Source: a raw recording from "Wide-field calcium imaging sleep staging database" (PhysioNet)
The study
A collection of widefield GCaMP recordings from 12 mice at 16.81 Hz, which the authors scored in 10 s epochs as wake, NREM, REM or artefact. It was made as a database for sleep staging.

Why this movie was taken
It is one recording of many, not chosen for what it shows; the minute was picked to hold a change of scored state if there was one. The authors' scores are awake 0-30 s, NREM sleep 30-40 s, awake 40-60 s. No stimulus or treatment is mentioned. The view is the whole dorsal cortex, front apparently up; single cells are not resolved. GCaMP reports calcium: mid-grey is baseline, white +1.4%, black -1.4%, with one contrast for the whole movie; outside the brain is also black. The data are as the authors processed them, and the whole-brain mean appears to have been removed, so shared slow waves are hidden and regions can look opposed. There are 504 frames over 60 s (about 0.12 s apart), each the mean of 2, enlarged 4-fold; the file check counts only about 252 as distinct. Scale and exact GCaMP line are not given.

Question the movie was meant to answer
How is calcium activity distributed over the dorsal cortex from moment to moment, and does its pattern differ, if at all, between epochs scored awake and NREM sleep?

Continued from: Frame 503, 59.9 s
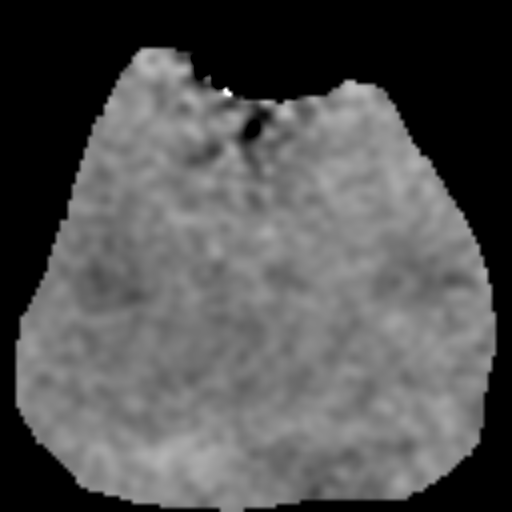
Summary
Cortical neurons take up calcium when they fire, so GCaMP follows regional activity, while callosal and shared thalamic input tend to pair the hemispheres. In scored wake, patterns were varied: a sensorimotor rise with movement at 7.3-8.5 s, brief visual-parietal bursts at 10.9 and 12.2 s (weaker at 13.2 s), and raised frontal motor cortex from 15.4 to 20 s with low visual-parietal cortex in one hemisphere. Anterior sensorimotor cortex fell at 29.6 s, just before scored NREM. From 32.8 to 36.4 s, visual-parietal cortex fired a train of bursts about 0.4-0.8 s apart, together in both hemispheres but about twice as strong in one, while anterior sensorimotor cortex was low. Activity then passed to parietal and somatosensory cortex until about 38 s, and the contrast had gone by 39.2 s. In later wake, sensorimotor cortex rose near 43, at 46.4 and from 48 to 52 s, hindlimb-parietal cortex dipped on both sides near 53.7 s, and the cortex neared baseline. Abrupt margin and sinus signals near 7.4, 13.9, 17.1, 25.8, 30.8, 37.8, 41.3, 44.7, 46.5 and 57.3 s probably reflect movement displacing the brain or its venous blood. Slower blood-volume changes may also have contributed elsewhere.

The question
The movie answers partly. Regional activity shifts within seconds; motor, sensorimotor and hindlimb areas are closely matched across the midline, lateral somatosensory areas much less so. The clearest difference between states is in timing: a 1-2 Hz burst train in visual-parietal cortex occurs only in scored NREM, whereas wake holds a few scattered bursts of the same place and shape. That fits local slow waves, which alternate active and silent states at 0.5-4 Hz [PMC5648115], but it is one episode. The posterior-high, anterior-low arrangement itself is not specific: it appears at 12.2 s in wake, and another recording of this mouse (Ms3-fc8) shows it in scored NREM and in the first two seconds scored awake. Nor did it follow the scored boundaries, as its anterior part began before 30 s and it ended before 40 s. One NREM epoch, 10 s scoring and probable vascular signals limit the comparison. Mean removal may also hide the shared slow waves that best distinguish NREM.

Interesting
1. Visual-parietal bursts favour the same hemisphere in wake (10.9 and 12.2 s) and scored NREM (32.8-36.4 s), by about two to three times, and a burst in Ms3-fc8 shows the same bias. This could reflect uneven circuit excitability or indicator expression, or optical differences. I am fairly sure of the bias, and its persistence favours a lasting cause, but not of which one. Hemodynamic correction and bilateral electrodes could separate these.

2. The wake bursts at 10.9 and 12.2 s look like single members of the NREM train. The mouse may have been drowsy, with local slow waves intruding into scored wake. I am fairly sure of the likeness, much less of the cause. Pupil size, EEG and data without mean removal would test it.

3. The same posterolateral margin turns strongly positive at 7.5-8.3, 13.8-14.1, 17.1, 26.0 and 41.3 s, with small bright spots just inside it at several of them. The brain probably shifts repeatedly along a similar path, perhaps with venous filling. I am fairly confident of a non-neuronal source. Body video, image registration and calcium-insensitive reflectance could distinguish displacement from blood volume.

